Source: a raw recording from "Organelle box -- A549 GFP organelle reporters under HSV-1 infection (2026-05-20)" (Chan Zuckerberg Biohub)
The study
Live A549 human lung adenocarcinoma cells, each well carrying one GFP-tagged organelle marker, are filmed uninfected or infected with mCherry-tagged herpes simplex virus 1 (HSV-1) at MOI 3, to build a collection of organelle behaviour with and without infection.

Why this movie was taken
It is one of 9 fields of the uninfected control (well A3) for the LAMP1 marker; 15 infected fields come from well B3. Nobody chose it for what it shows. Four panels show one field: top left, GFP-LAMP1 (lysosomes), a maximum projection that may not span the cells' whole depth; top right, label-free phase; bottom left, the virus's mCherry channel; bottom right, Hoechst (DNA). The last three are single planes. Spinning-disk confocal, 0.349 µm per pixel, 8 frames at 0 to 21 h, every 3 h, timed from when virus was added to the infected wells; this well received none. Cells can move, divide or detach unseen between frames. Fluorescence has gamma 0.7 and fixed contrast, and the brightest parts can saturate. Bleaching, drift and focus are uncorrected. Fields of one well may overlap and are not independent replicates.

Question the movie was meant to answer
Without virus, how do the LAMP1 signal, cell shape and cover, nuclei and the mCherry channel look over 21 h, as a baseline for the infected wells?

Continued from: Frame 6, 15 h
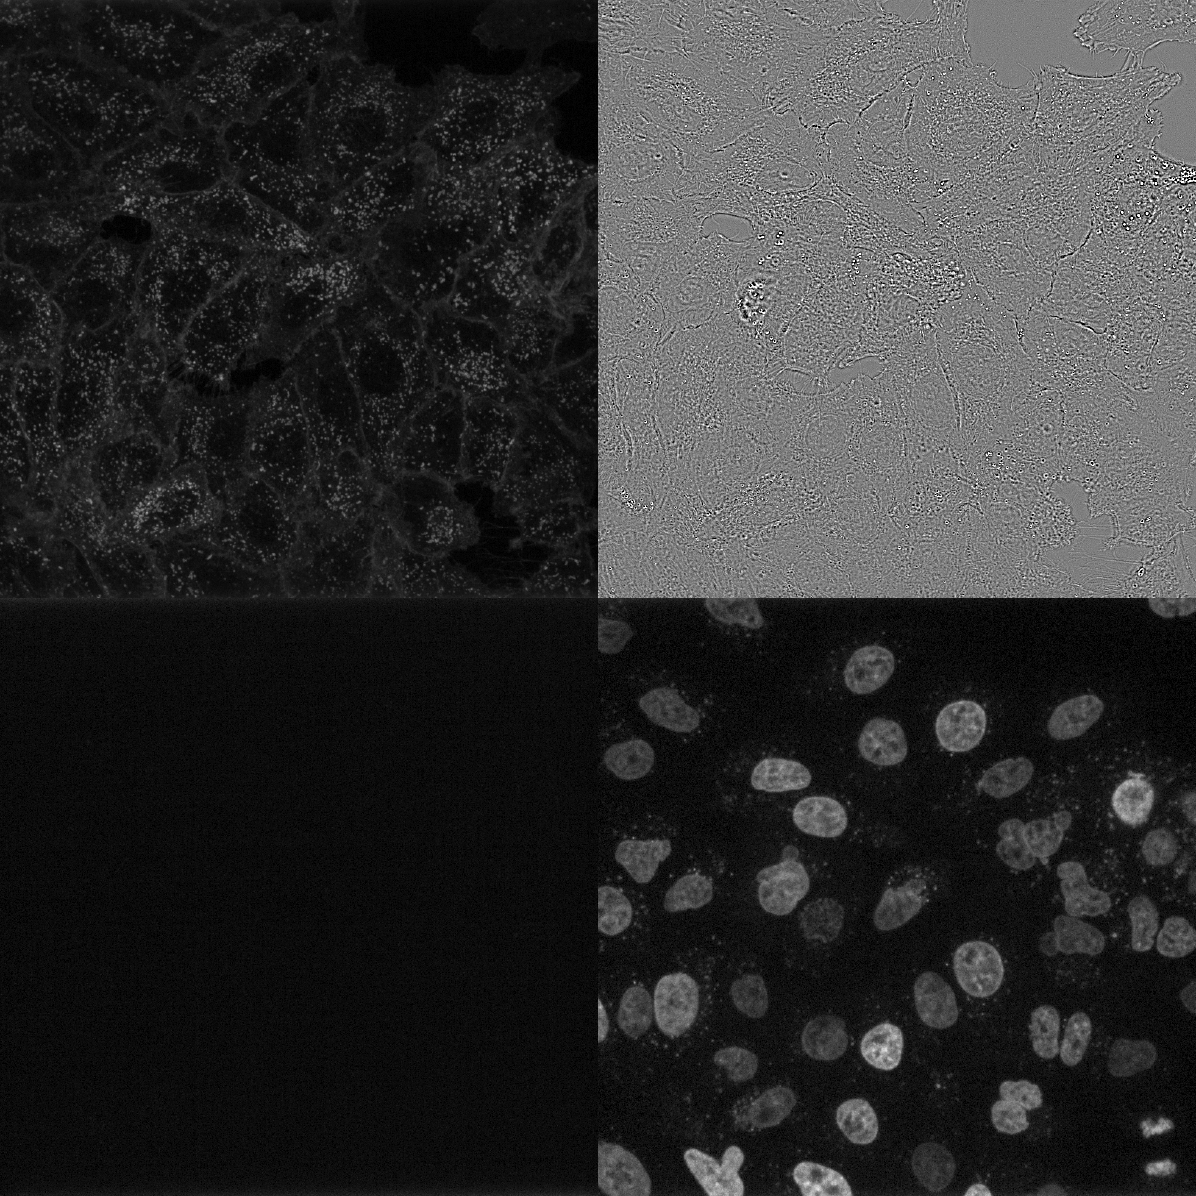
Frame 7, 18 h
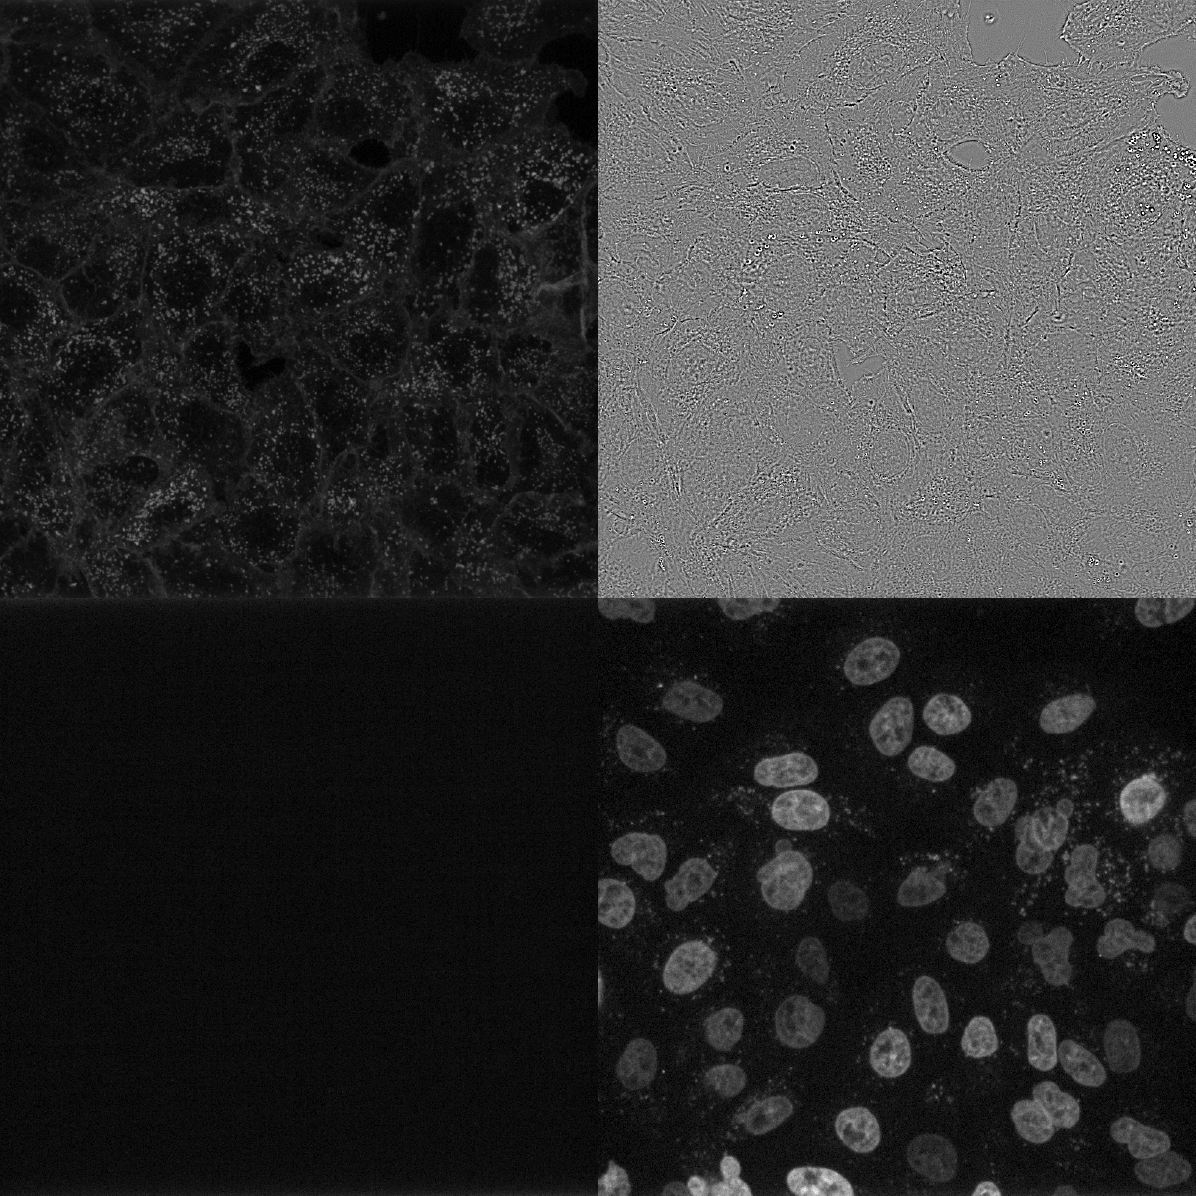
Without virus, the layer keeps dividing and closing its gaps. At the lower right, two decondensed nuclei about 14 µm apart, one of them lobed, now lie where the 15 h anaphase plates were. They are probably its daughters, and the cells have covered the gap beside them. Higher up, two large nuclei have each been replaced by a smaller pair, about 19 and 33 µm apart, probably divisions that began and ended between frames. A new hole beside the closer pair may mark incomplete respreading. The upper-left hole has closed and the lower-centre one has shrunk.

The nucleus I called bilobed now looks like two touching nuclei, so it may have been a daughter pair. The patchy nucleus appears smooth again, arguing against lasting damage. At the bottom-left edge, a forked nucleus shows several rounded lobes. It has probably been the same bright, forked nucleus since 0 h, when it already had a nearly separate round lobe, so this is a standing irregularity rather than new fragmentation.

The suspected multipolar products remain lobed. Their lysosomes have enlarged further, some now ring-like, as expected for a membrane marker on swollen compartments. Hoechst specks have multiplied there and largely coincide with LAMP1 puncta, supporting lysosomal dye trapping. The micronucleus persists, LAMP1 remains punctate and mCherry dark.

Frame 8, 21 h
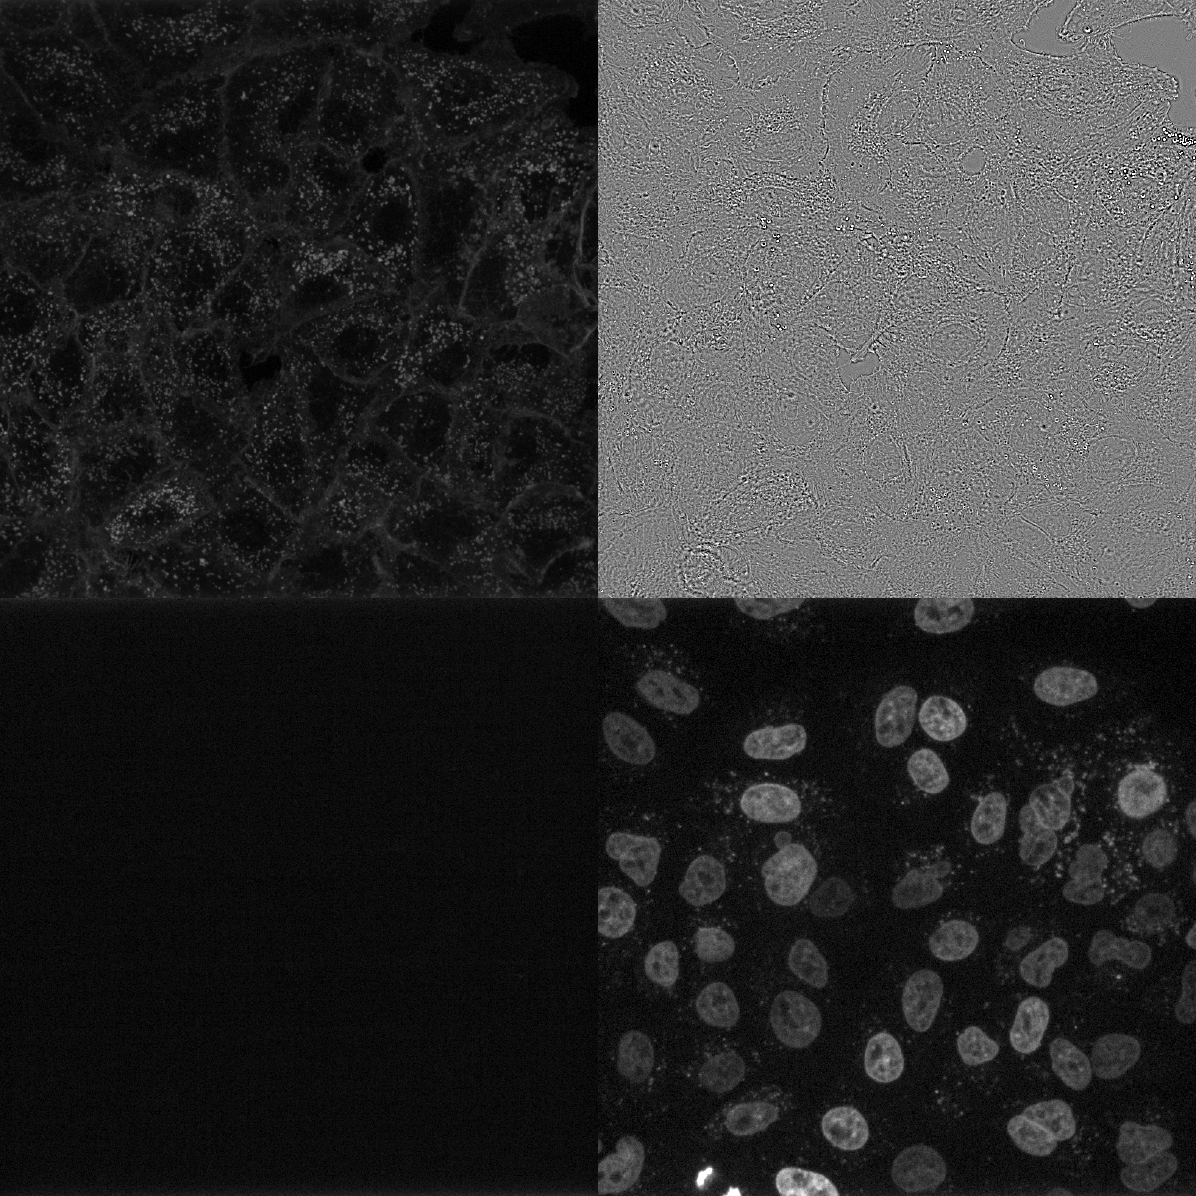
The uninfected layer is still dividing and spreading. Where the lobed nucleus lay at the bottom-left edge at 18 h there are now two compact, intensely Hoechst-bright chromatin masses. The complete one is a bar about 9 by 4 µm, the size of the earlier anaphase plates, and the second, cut by the edge, lies along its short axis. Phase shows a rounded cell there, with LAMP1-marked fibres across a small gap beside it. The cell is therefore probably in anaphase despite its forked nucleus; because the edge cuts it off, apoptotic condensation remains possible.

On the left, two smaller nuclei about 19 µm apart have replaced a large one, probably another division completed between frames. Cells have shrunk the hole beside the 18 h pair and advanced into part of the upper gap, while the upper-right gap has widened as its bordering cells moved.

The suspected multipolar products and micronucleus persist, and the products' lysosomes stay enlarged. Hoechst specks surround more nuclei and mostly coincide with LAMP1, fitting continued lysosomal dye trapping. LAMP1 stays punctate and mCherry dark, so the baseline for infected wells includes division, irregular nuclei and locally swollen lysosomes, but no clear death in this field.

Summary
Without virus, these A549 cells behave as a migrating, proliferating epithelial layer. At 0 h they formed a sheet with looser groups, some with beaded, blebby margins. By 6 h crawling and spreading had joined the groups and flattened the blebby cells. At 9 h five mitotic cells had rounded up, leaving LAMP1-marked retraction fibres. By 12 h those figures were gone, one cell was in metaphase, and a multilobed nucleus had become several separate masses with new LAMP1-marked borders between them. By 15 h the metaphase cell had probably divided, while another cell was in anaphase or telophase. Respreading and crawling then closed most gaps, and cover rose from about 78% at 0 h to 98% at 21 h.

Visible nuclei rose from roughly 34 to just over 50, through division, probably with migration and separation of lobes contributing. LAMP1 lysosomes remained discrete, dispersed or massed beside nuclei, but those in the suspected multipolar products enlarged after 12 h. A bottom-left cell at 21 h, its nucleus probably forked since 0 h, was probably in anaphase; no cell clearly died.

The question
Largely answered for this field. Uninfected cells keep punctate LAMP1, become more confluent (compare 0, 6 and 21 h), and round up reversibly, both in mitosis (9 and 12 h) and outside it (3 to 6 h). Their nuclei are mostly oval with dark nucleoli, but lobed nuclei, a micronucleus (3 to 21 h) and a suspected defective division (12 to 21 h) occur without virus. mCherry stays at background in every frame, whereas an infected field rises from 9 h and saturates by 15 h. The brightest LAMP1 puncta lose roughly 40% of their intensity by 21 h, and two other control fields show a similar decline, but uncorrected bleaching, focus and flattening prevent reading this as less LAMP1. One field at 3 h intervals cannot give rates of division or death, or well-to-well variation.

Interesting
1. The multilobed cell may have divided multipolarly between 9 and 12 h: three nuclear masses, each with its own lysosome cluster, lay between new LAMP1 borders and were still lobed at 21 h. This could reflect polyploidy with extra centrosomes. Moderate confidence, since no spindle was seen. Test: label tubulin, centrosomes and membrane, and film every 5 minutes.

2. Lysosomes in those products became larger and partly ring-like from 15 h (median apparent width about 0.7 µm at 12 h, 0.9 µm by 18 to 21 h, against 0.8 µm elsewhere), while Hoechst specks multiplied there. Across the field specks roughly doubled, as in two other control fields, and most coincided with LAMP1 puncta (74 to 91%, against 21 to 34% after shifting one image). Lysosomes may therefore be trapping dye; some weak-base drugs do enlarge lysosomes by fusion [PMC7022710], but whether Hoechst causes the swelling is a guess. Good confidence in the overlap, moderate in the swelling, low in its cause. Test: film without Hoechst, and neutralise lysosomes with bafilomycin.

3. Five mitoses coincided at 9 h, against one clear figure at 12 and at 15 h and a probable one at 21 h. Three other control fields showed no comparable cluster at 9 h, so chance is more likely than synchrony across the well. Low confidence, given the small numbers. Test: count mitoses across all control fields, starting from separately seeded wells and including unimaged ones.

